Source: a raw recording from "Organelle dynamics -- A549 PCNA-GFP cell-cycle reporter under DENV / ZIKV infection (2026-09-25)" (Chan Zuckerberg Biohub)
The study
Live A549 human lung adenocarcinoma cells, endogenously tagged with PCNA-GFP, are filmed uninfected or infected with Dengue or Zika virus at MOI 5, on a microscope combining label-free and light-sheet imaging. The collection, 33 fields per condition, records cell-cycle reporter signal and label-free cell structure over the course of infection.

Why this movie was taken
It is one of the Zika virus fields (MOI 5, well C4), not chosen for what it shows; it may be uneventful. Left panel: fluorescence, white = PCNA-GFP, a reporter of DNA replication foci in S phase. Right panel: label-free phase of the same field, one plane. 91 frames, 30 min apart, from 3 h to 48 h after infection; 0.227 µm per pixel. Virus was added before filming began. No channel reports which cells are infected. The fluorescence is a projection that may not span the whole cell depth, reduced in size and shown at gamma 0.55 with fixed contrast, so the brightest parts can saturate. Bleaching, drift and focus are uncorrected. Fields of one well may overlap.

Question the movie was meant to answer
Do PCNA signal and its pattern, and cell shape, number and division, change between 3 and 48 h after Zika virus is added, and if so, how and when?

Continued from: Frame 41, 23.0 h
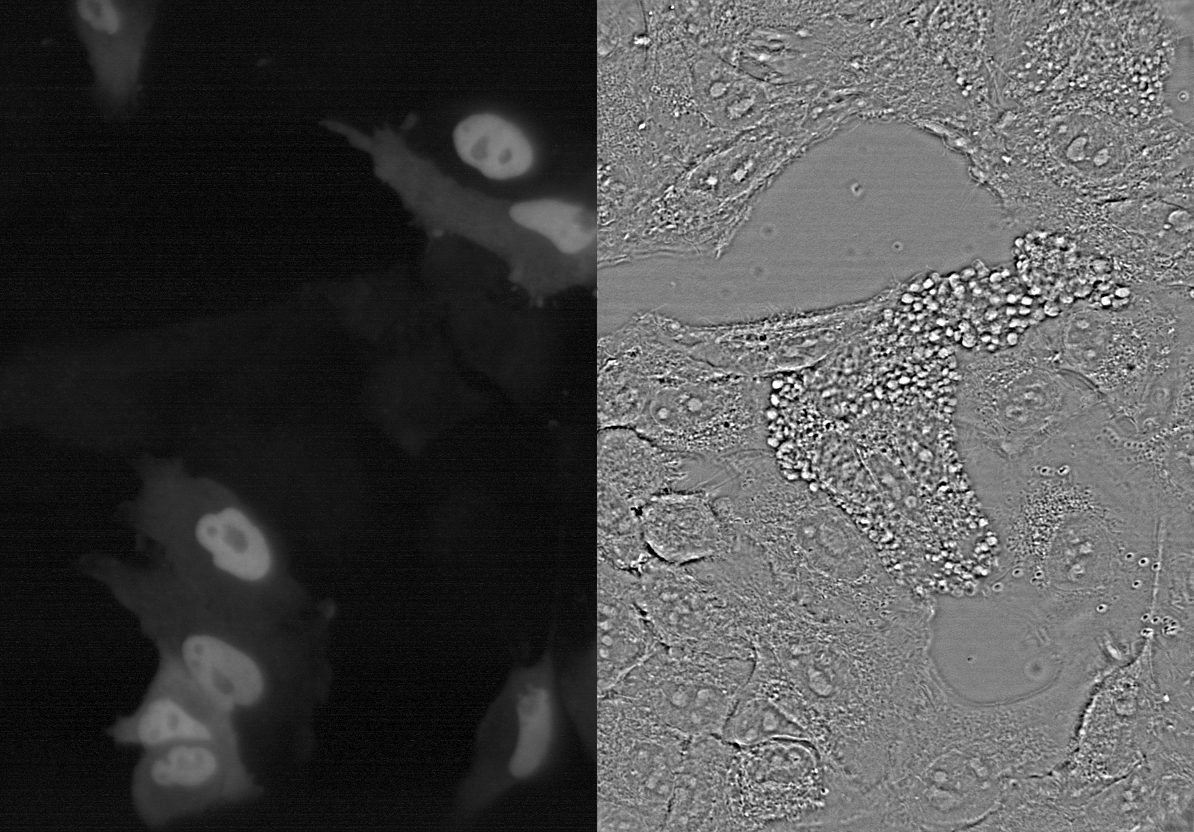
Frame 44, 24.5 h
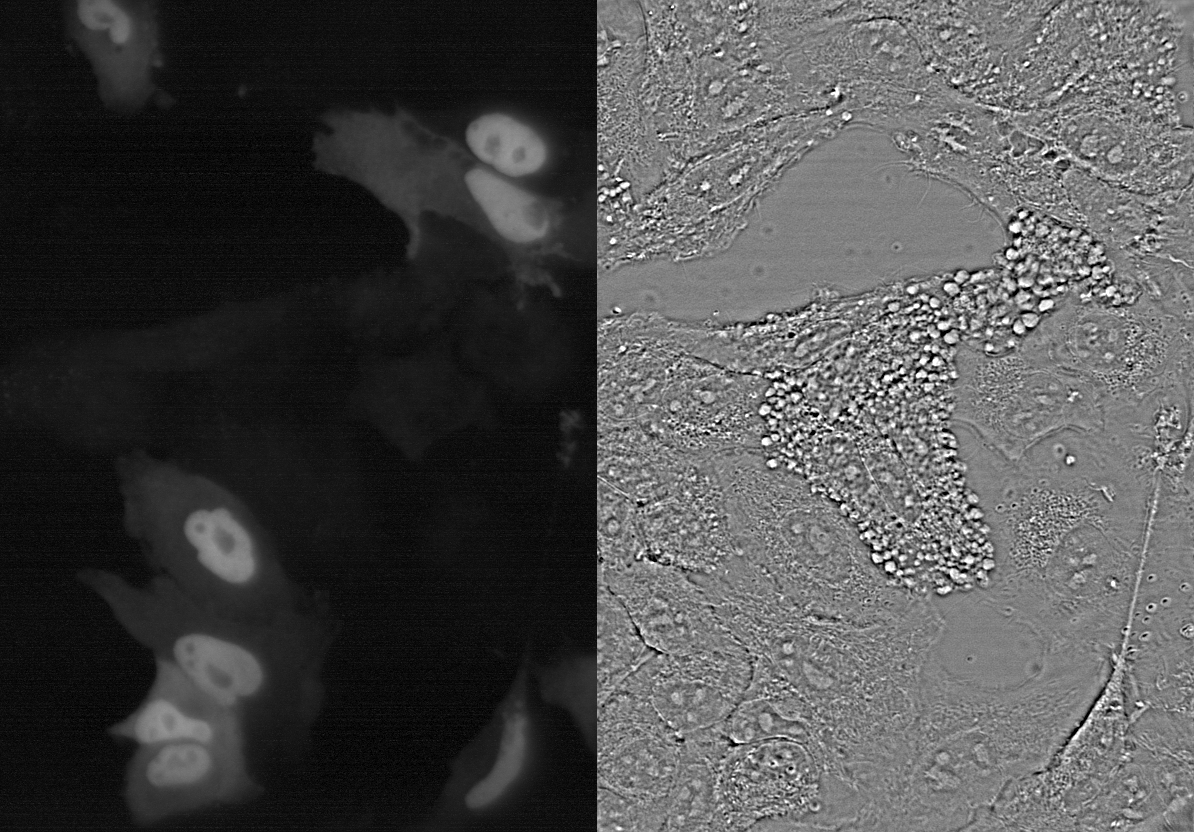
Cells are mainly migrating and re-spreading in this interval, and I see no new mitotic rounding. The labelled cell along the upper gap turns its pointed front into a broad lamella by 24.5 h, and its tapered nucleus follows while ragged protrusions remain at its side and rear. This fits actin-driven spreading into free space, with the nucleus drawn along behind.

The lower daughter of the edge division becomes strongly stretched. Its body and curved nucleus shift away from a long thin process whose ruffled tip, carrying PCNA-GFP from 23.5 h, changes shape with little net advance. The tip is probably still adherent, so the moving body pulls the process out.

The compact cell at the left edge flattens by 23.5 h, as expected after division. The droplet band along the gap stays coarse about three hours after its cells probably divided, so temporary crowding explains it less well.

No labelled nucleus has shown clear S-phase foci in 21.5 h. Blur is an unlikely reason, since foci are obvious in uninfected fields filmed the same way. The smooth nuclei hold about as much PCNA as uninfected cells soon after division, and about a third of that in G2, so these few cells probably sit in G1. Cell death is not evident.

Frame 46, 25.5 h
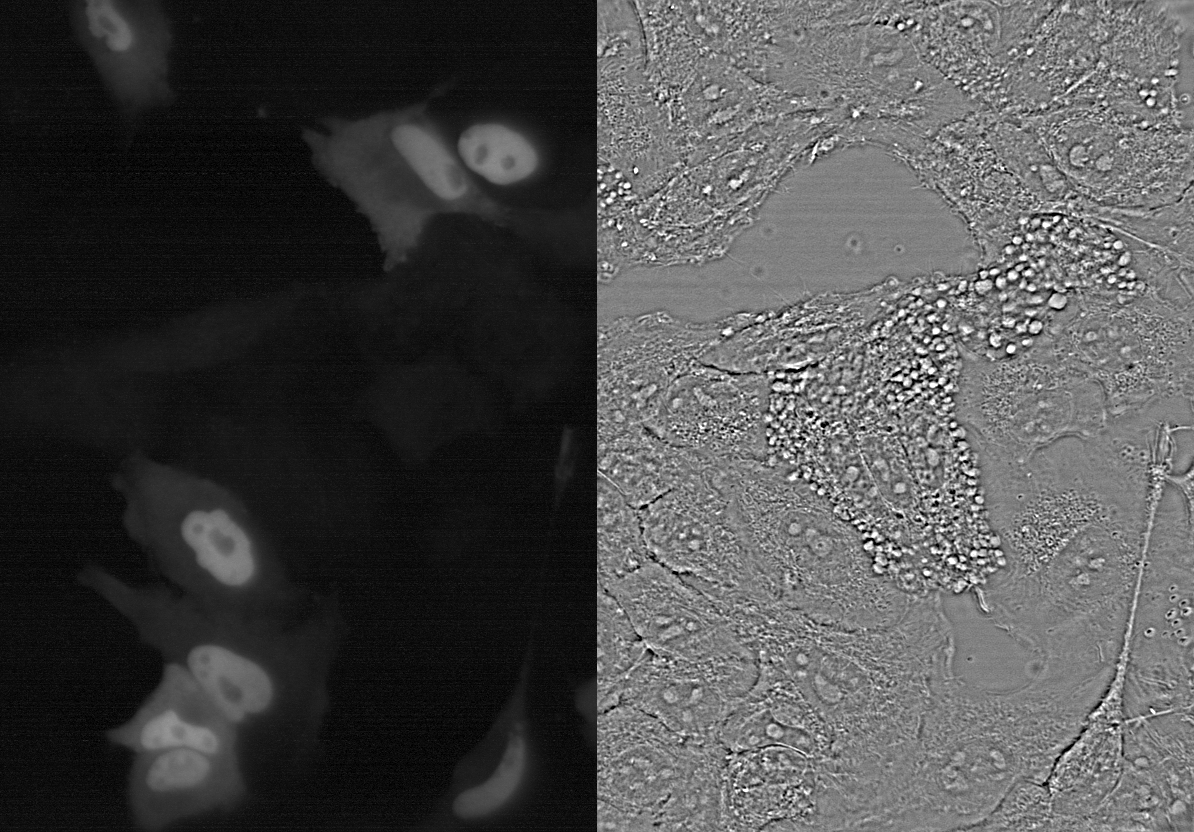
The labelled cell at the upper gap finishes a migration step, its rear catching up with its front. Its broad lamella advances little, but the nucleus slides forward beside its neighbour's, narrowing into a rod with smooth PCNA-GFP, most of the movement coming by 25.0 h. The ragged rear protrusions shrink, then disappear by 25.5 h. This fits actomyosin-driven nuclear movement and release of rear adhesions.

The stretched edge daughter keeps its long process, but the ruffled tip narrows to a thin streak by 25.5 h as the curved nucleus shifts slightly farther away. The tip is probably losing its lamella under tension while remaining attached.

Both gaps narrow as neighbours spread into them. In the dense mass, nuclei become easier to see between droplets, and the band above it loosens into separated droplets. Slow re-spreading may therefore explain some of the lingering crowding I questioned at 24.5 h.

I see no new mitotic rounding, clear S-phase foci or cell death.

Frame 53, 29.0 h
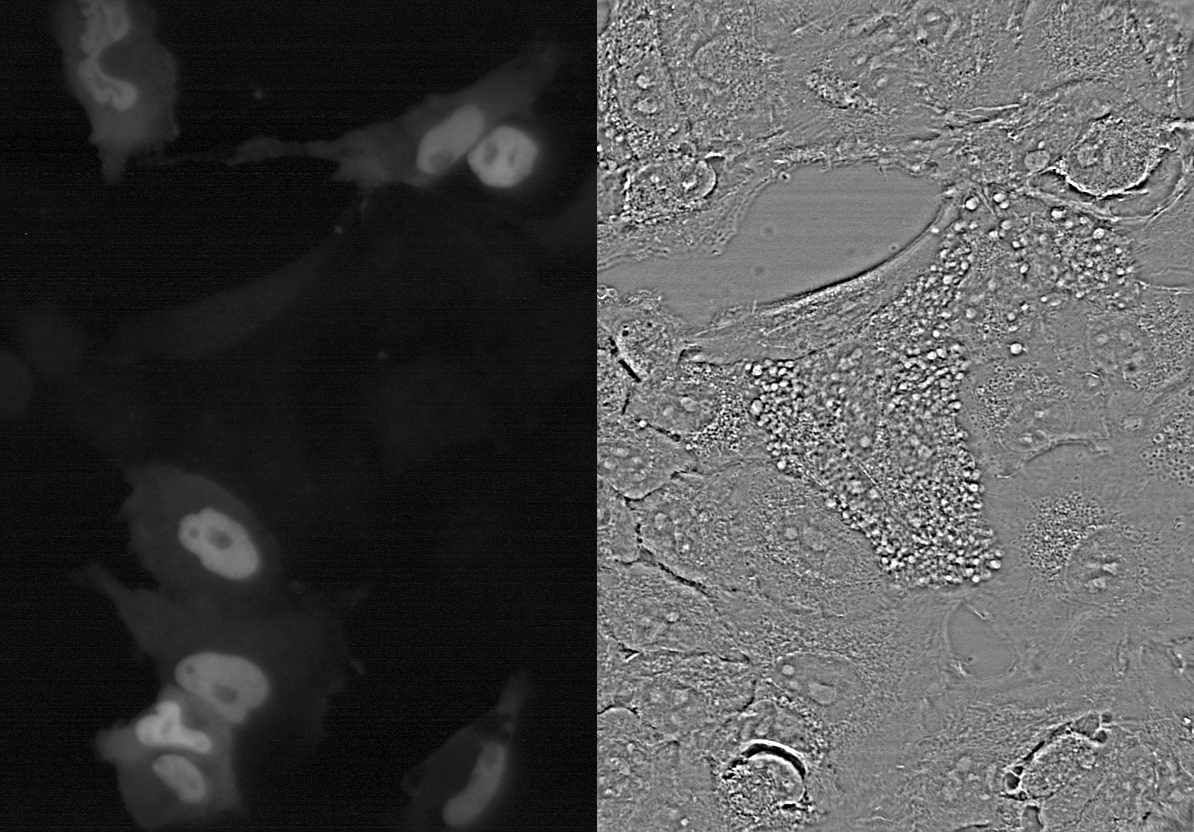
Four cells thicken around intact nuclei from about 27 to 28 h, the clearest hint so far of cytopathic change. Dark and bright crescents outline the perinuclear region of the smooth-nucleus cell at the upper right, an unlabelled cell left of the upper gap, the edge daughter, and the lower of the compact cell's two daughters. PCNA-GFP stays nuclear in the labelled ones, arguing against mitotic rounding. In other work Zika gathers ER into a perinuclear replication compartment [PMC10754076]; such a mass would also fit the deeply curved nucleus at the top and the lobed nucleus of the upper of the two sisters, but crowding or contraction could explain these changes.

Division continues: a sphere at the left edge at 28.5 h becomes two bodies by 29.0 h, probably daughters.

The labelled cell at the upper gap abandons its lamella. Its nucleus rotates as its body lengthens away from the gap, while a thin process grows along the margin. The stretched daughter's process recoils between 26.0 and 26.5 h, supporting tension on an adherent tip, and the cell's thickening follows within the hour.

Droplets above the dense mass disperse, favouring slow re-spreading. I see no clear S-phase foci.

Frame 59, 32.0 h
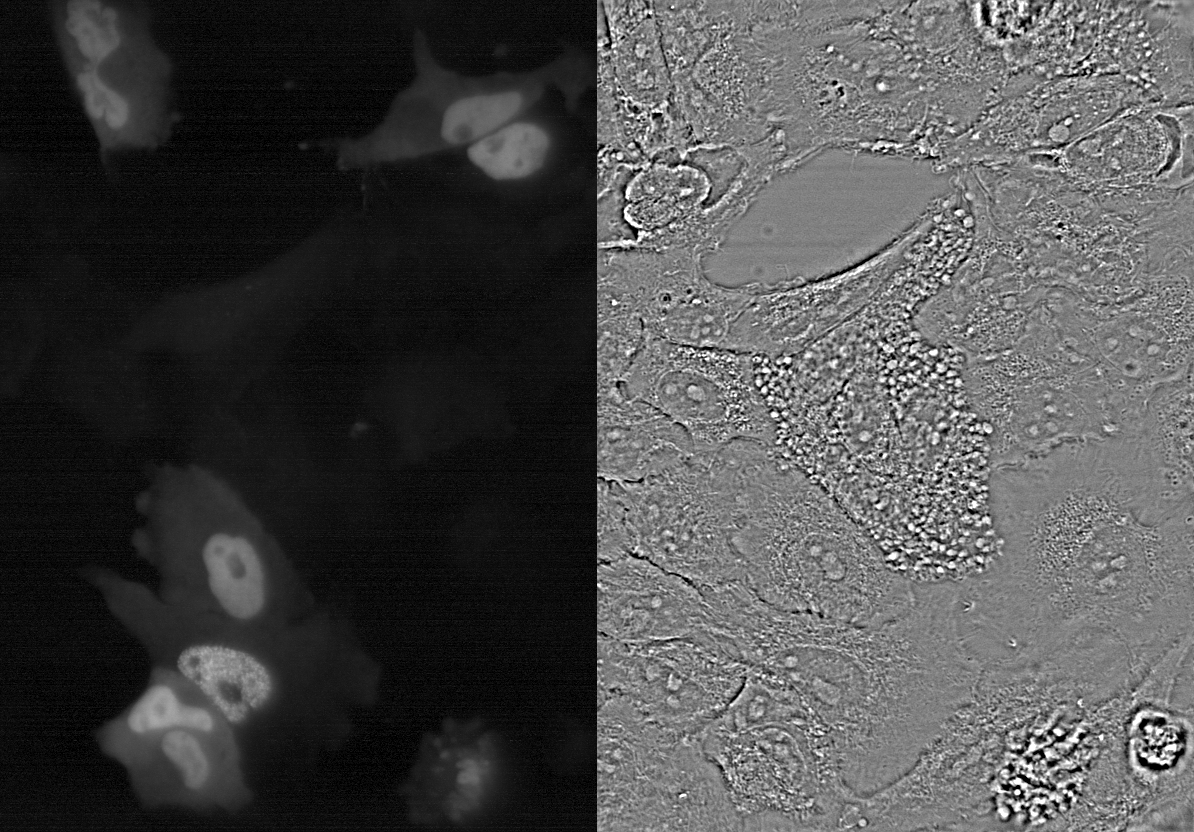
One labelled cell has begun replicating its DNA, while the cells around it start to die. In the nucleus touching the lobed one, PCNA is smooth at 29.0 h and slightly grainy at 29.5 h. By 30.0 h it is gathered into many coarse foci, which become finer and denser by 32.0 h, sparing nucleoli. Clamps loading at many origins in early S phase would do this, and uninfected nuclei enter S phase with the same sudden clumping. Zika exposure has therefore not prevented S-phase entry here. The labelled nucleus above stays smooth, so the two are not synchronised.

The edge daughter, thickened since 27 h, keeps a smooth nucleus until 31.0 h, has a broken-up one at 31.5 h and is a mass of blebs at 32.0 h, probably apoptotic. A cell at the right edge has blebbed since 29.5 h and compacts; another at the top looks similar but is less certain. Virus-induced death is plausible, though unproven without an infection marker. Thickening does not lead to death at once: the lower sister beside the lobed nucleus looks flatter by 30.5 h.

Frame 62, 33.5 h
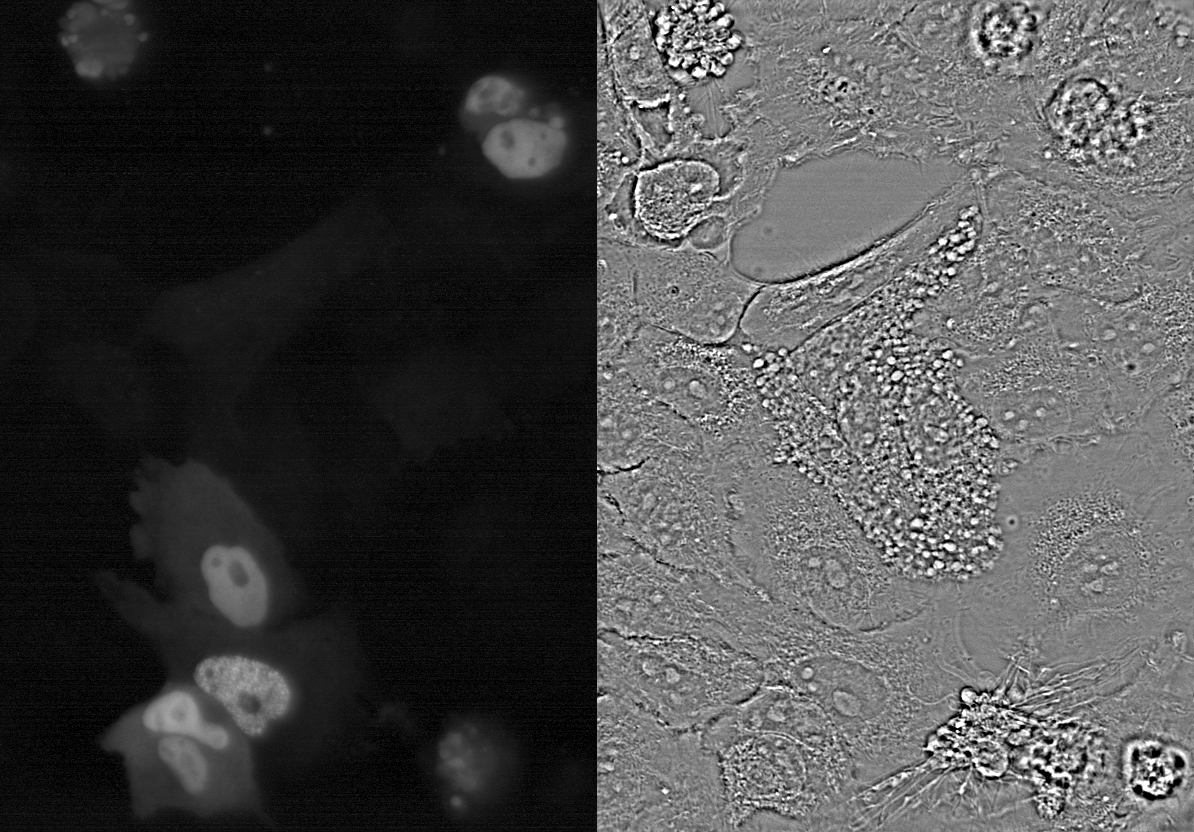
Cell death is spreading: at least three more cells collapse within 1.5 h, probably by apoptosis. One of the two adjacent labelled cells near the upper gap, the former migrator, pulls in its lamella by 32.5 h, leaving a taut strand. By 33.0 h it is a blebbing mass with a shrunken, uneven PCNA-positive nucleus, while its neighbour's nucleus stays smooth. Actomyosin contraction after caspase activation could produce this sequence.

Beside the dead edge daughter, a faintly labelled or unlabelled cell contracts by 33.0 h into dark blebs anchored by retraction fibres. The top cell with the deeply curved nucleus is still flat then, but by 33.5 h it is a blebbed ball with PCNA spread through it. Mitosis also disperses PCNA, but the heavy blebbing favours death.

Clustered timing fits late Zika cytopathology. Uninfected fields filmed the same way remain intact sheets with no such collapses, so phototoxicity alone is a poor explanation, though which cells are infected is not reported. Susceptibility differs: the replicating nucleus keeps its foci, and the lobed-nucleus cell and droplet-rich mass remain attached. I see no convincing new mitosis.

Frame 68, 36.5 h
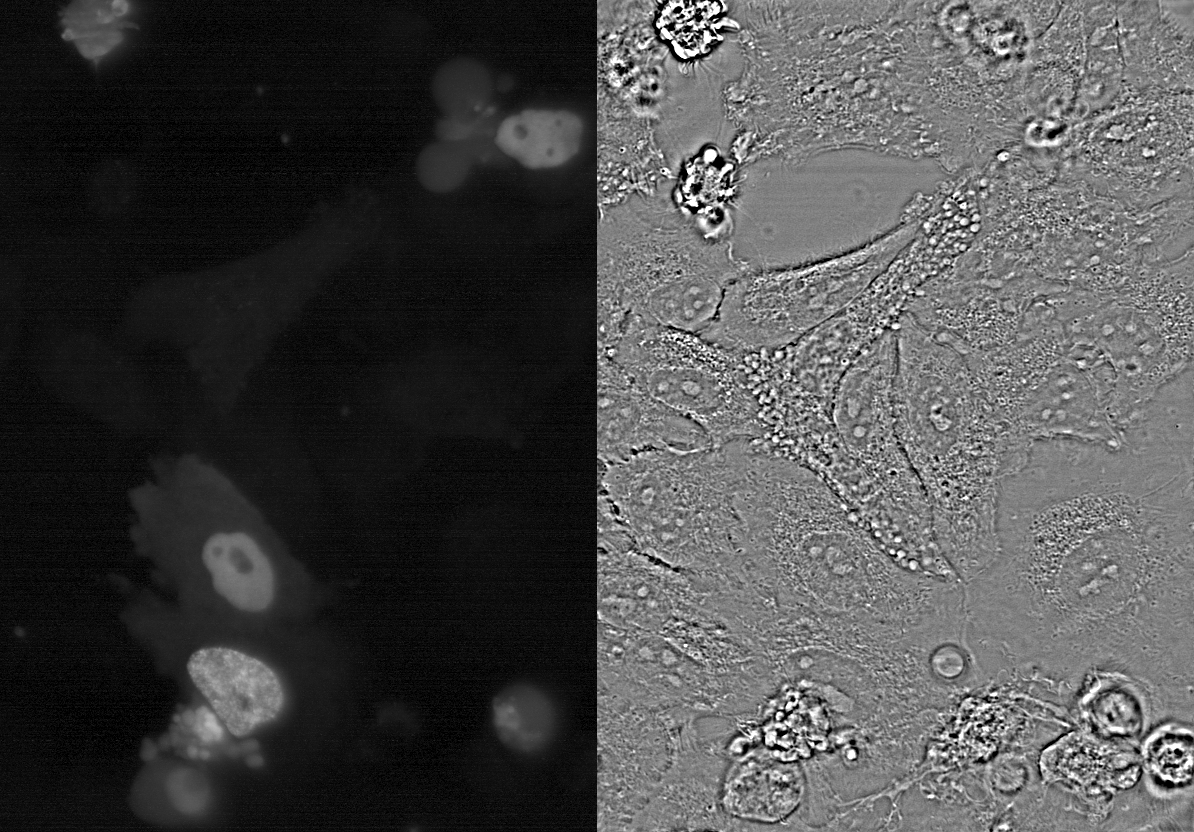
Death now reaches both of the compact cell's daughters. The lower sister, thickened earlier, contracts from 34.0 h into a granular ball and stays round, with PCNA still enriched in a central patch. That looks more like a dying cell than mitosis. The upper sister, the lobed-nucleus cell, keeps its nucleus until 36.0 h, then within 30 min collapses into blebs with fragmented PCNA, probably apoptosis. They fall about two hours apart, as separate cells. Unlabelled cells also bleb at the upper left at 34.0 h, left of the upper gap at 35.5 h, where a thickened cell had flattened by 35.0 h, and beside the edge daughter's corpse at 35.5 h.

Earlier corpses change too: the dead former migrator puts out smooth, faintly PCNA-filled balloons by 35.0 h, and the edge daughter's remains swell by 36.5 h. This fits secondary necrosis, as failing membranes let water in.

The replicating nucleus survives beside its dying neighbour. Its PCNA pattern is dense and fine, and its total PCNA has nearly doubled since 30 h while the nucleus enlarges, consistent with continuing S phase. The cell above stays smooth.

In the dense mass, boundaries between nuclei stand out more sharply. The right cell looks depleted of droplets at 36.5 h, but droplet contrast fluctuates with focus.

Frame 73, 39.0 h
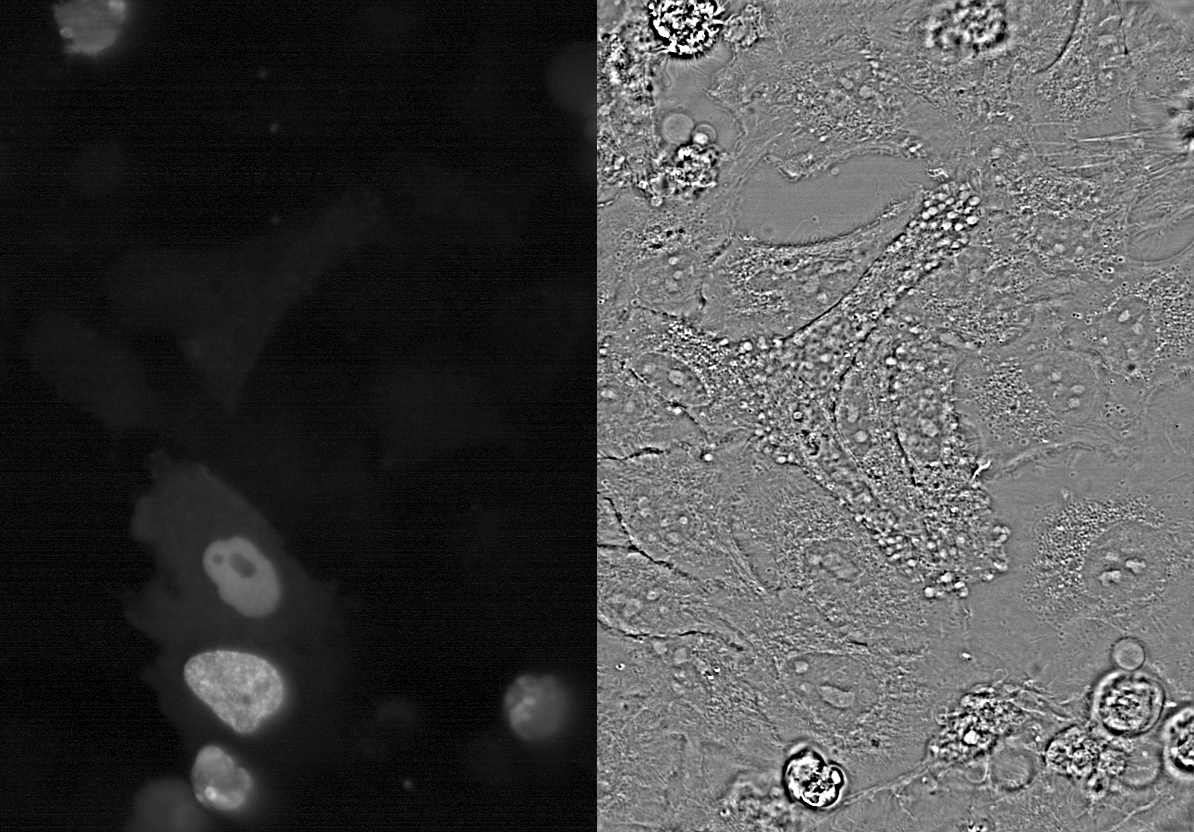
Survivors keep replicating and spreading while cells already dying break down further. The lobed-nucleus cell's blebs gather by 37.0 h and become a compact, detached-looking body that still holds PCNA by 37.5 h, as expected late in apoptosis. Its rounded lower sister loses its sharp outline and PCNA-rich centre as it nears the edge, probably through membrane failure, though it may be leaving view. The corpse beside the upper gap balloons at 37.0 h.

The replicating nucleus has carried foci for nine hours and its PCNA keeps accumulating. Its pattern gains somewhat larger patches, suggesting mid S phase; it has not reached the sharp, bright clusters that uninfected nuclei show in the last hours of S phase.

The smooth-nucleus cell at the upper right, thickened since 27 h, leaves abruptly between 38.5 and 39.0 h, along with the dead migrator's balloons. Straight fibres left behind suggest sudden contraction and detachment, perhaps death.

Droplets reappear throughout the dense mass's right cell, so my 36.5 h reading of depletion looks wrong. Its droplet-laden margin spreads into the lower gap. I see no new mitosis.

